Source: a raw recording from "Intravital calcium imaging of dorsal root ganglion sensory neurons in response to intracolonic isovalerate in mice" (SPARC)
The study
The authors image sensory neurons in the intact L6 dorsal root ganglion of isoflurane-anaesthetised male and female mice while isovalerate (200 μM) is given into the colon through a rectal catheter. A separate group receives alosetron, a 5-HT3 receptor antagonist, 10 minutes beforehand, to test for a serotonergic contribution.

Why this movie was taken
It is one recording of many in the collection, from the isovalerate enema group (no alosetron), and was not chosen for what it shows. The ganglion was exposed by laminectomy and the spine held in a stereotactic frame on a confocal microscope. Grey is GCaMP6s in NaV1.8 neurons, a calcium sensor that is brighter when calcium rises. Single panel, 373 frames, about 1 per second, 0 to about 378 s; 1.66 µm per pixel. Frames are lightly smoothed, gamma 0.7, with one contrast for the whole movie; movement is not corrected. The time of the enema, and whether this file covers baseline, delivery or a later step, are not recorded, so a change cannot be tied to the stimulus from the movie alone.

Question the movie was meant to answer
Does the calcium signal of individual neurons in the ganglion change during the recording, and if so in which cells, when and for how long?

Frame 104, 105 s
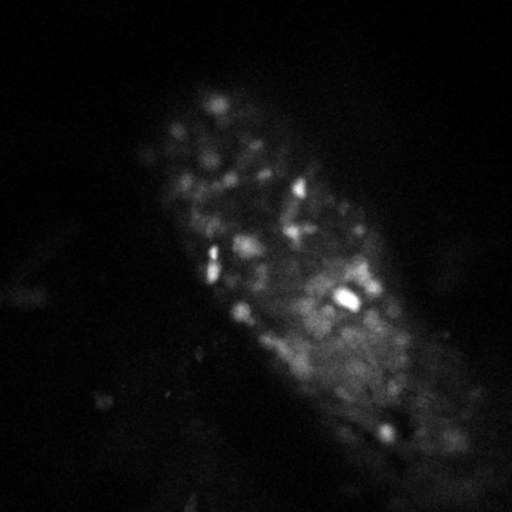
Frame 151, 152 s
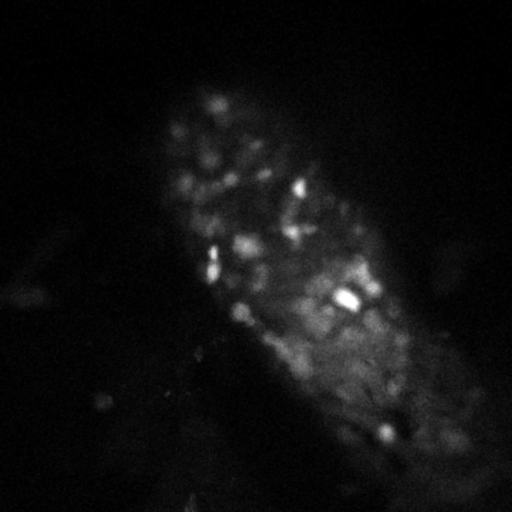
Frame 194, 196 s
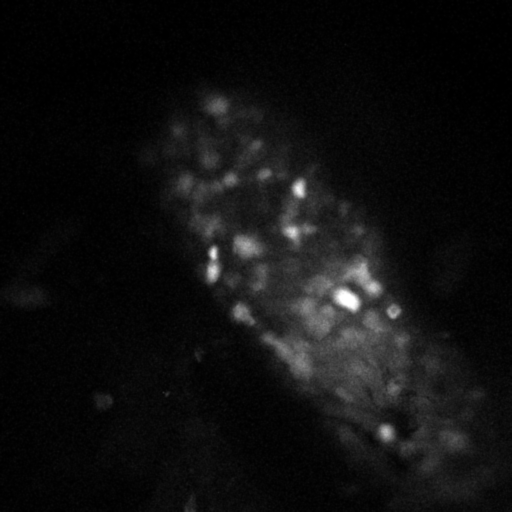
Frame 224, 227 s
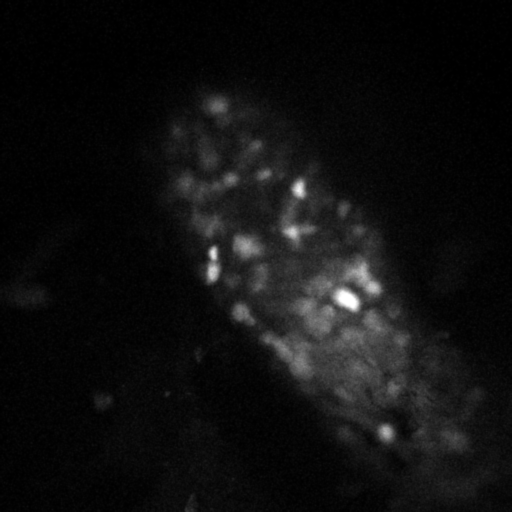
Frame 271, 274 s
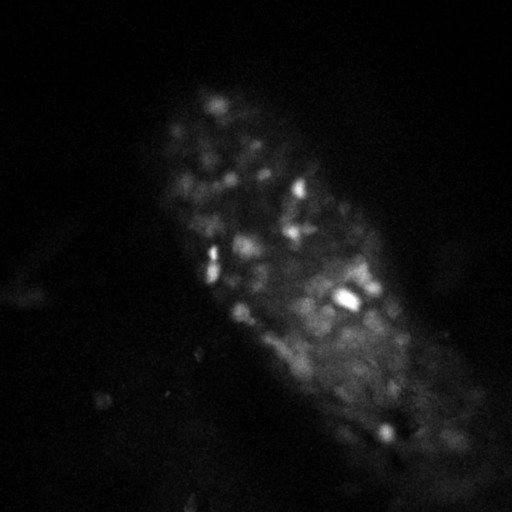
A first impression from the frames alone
At least seven distant small neurons raised together at 193 to 196 s, with a two-cell precursor at 185 s. DRG somata have almost no synapses on them, so near-simultaneous bursts several hundred micrometres apart need a shared peripheral input, a common systemic drive, or chance. The ring-shaped neuron is plainly lit at 194 and 196 s while larger steady neurons do not change, which argues against focus or lamp drift. Two of these cells had already risen together at 185 s, so the event may come in repeated volleys. A colonic contraction, fluid delivery or movement of the preparation are guesses; the enema time is unknown.

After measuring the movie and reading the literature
Scattered pelvic sensory neurons light up together
In the nerve ganglion that serves the lower gut and bladder, 8 of 17 active, separate nerve cells brightened within a few seconds of each other, more than chance allows, and similar group events passed the same strict test in three of five other recordings; the cause is unknown.

Sensory cell bodies in a dorsal root ganglion have almost no synapses on them (established knowledge), so distant ones rising together suggest an outside cause. First, what could not be tested: no enema time, pressure, breathing or movement log exists, so the cause is open.

The event is there. In the strictest test, with local background subtracted and cells at least 41 um apart, 8 of 17 active cells began to rise within five frames near 194 s; none of 3000 shuffles exceeded six. Looser tests gave 9 and 10 of 19, spread over up to 693 um. The brightest soma changed by 0.1% and no cell fell, as motion would cause, though faint haze rose by 2-6% in some control areas. The cells were not exactly simultaneous: the ring-shaped cell led by about three frames. Some fell within 2-5 s; three at the far end stayed raised for 20-30 s.

The earlier rise is real in three cells, but three is chance level. A later event near 367 s, missed by the first reader, is weaker: 5 of 17 cells, p=0.014.

Group events pass the same test in three of five other movies (7 of 27, 7 of 27 and 8 of 31 cells) and fail in two (7 of 35 and 3 of 12). Two of the three are from the alosetron group. The files may predate the drug, so I do not claim independence from serotonin.

The likeliest cause is a brief mechanical event in the colon, bladder or body surface (0.6, inferred). L6 holds most lumbosacral colorectal afferents recorded in mouse, most classes spread through it (PMC6513768). Against it: six of seven volley pairs share no more cells than chance, the ripple in sustained cells is irregular and was chosen after the fact, and colonic pressure waves in conscious mice last over 50 s (PMC7954293). The enema itself could have caused the main event. Drive within the exposed ganglion is possible; the nearest paper opened, PMC12140901, shows clustered firing, but of adjacent cells in injured ganglia and never in sham mice.

The record does not mention co-activation, and the parent paper could not be read. What remains as new is narrow: scattered co-activation in L6 in four of six movies without reported nerve injury. Common activation by an organ's movement would be ordinary physiology. If so, counting single cells as drug responders would mix the two; pressure and enema logs would decide.

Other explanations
1. Enema delivery or catheter handling (about 0.2, inside the 0.6). FOR: one abrupt event, unknown enema time. AGAINST: a weaker second volley 170 s later.
2. Skin, tail or limb input or reflex movement (about 0.15, inside the 0.6). FOR: L6 has somatic afferents too (established knowledge). AGAINST: no movement step in the image.
3. Systemic or within-ganglion drive, such as blood pressure, vessel motion or surgical irritation (0.2). FOR: median pair distance is shorter than for all active cells, with a far-end cluster; the ganglion was exposed. AGAINST: published clustered firing is between adjacent neurons and never seen in sham mice; here up to 693 um.
4. Isovalerate acting by serotonin and 5-HT3 receptors (0.1). AGAINST: peaks in two movies of the alosetron group. But those files may precede the drug or the enema, so this is weak evidence and does not show independence from 5-HT3.
5. Chance (0.02 for the main event; higher for the second volley, p=0.014 before counting movies). Shuffles assume independent cells with stationary rates.
6. Focus, lamp, motion or scattered light (0.03). AGAINST: 8 of 17 after local background subtraction, no falls, steady bright somata. FOR: haze near the far end, and 19 pooled to 17.
Remaining 0.05: unlisted.

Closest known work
Nearest opened: PMC12140901 (passages), in vivo 'clustered firing' of DRG neurons. Same: neurons activate together sporadically. Differs: adjacent cells, nerve-injured lumbar ganglia, absent in sham mice. LEFT AS NEW: co-activation of scattered cells in L6 ganglia of mice with no reported nerve injury, in 4 of 6 movies (this one plus 3 of 5).
PMC6513768 (passages): L6 colorectal afferents ex vivo, 90.8% of recorded afferents in L6, high-threshold muscular class clustered, the others spread; imposed distension.
PMC11017743 (passages): spontaneous L4 activity; says imaging allows study of coordinated firing; none in passages read.
PMC6625980 (passages): 4.3% of neurons active under anaesthesia, transients 5.8 s in awake mice.
PMC3791392 (passages): stretch-evoked synchrony within single rectal afferent endings, not between cell bodies.
PMC7954293 (passages): colonic pressure waves in conscious mice, over 50 s.
PMC13257258 (passages): review of the parent study.
PMC7991386 and PMC9200837: seen in search only.

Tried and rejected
Repeats in 4 of 5 movies: narrowed to 3 of 5, other8 fails the strict test. Second volley as strong as the first: narrowed, p=0.014. Precursor as a volley: at chance. Paired events at about 102 and 154: chance. Fixed ensemble: one of seven pairs. Shared 7 s oscillation: not supported, only an irregular post hoc ripple. 'Not 5-HT3 dependent': withdrawn, as protocol step is unknown. Focus, motion, lamp: rejected for the main event by steady somata, subpixel shift and no falling cells.
COULD PROCESSING MAKE IT? Not a projection and not an excerpt: every frame was used. Files are lightly smoothed in space, 8-bit, with gamma 0.7, undone here. Light smoothing cannot join cells 41 um or more apart; gamma and clipping alter sizes, not onset times. Out-of-focus light could spread one bright cell's rise, which is why the strict test subtracts local background. My 3-frame averages and 5-frame window limit claims to a few seconds; scanning at 1 Hz cannot show finer synchrony.

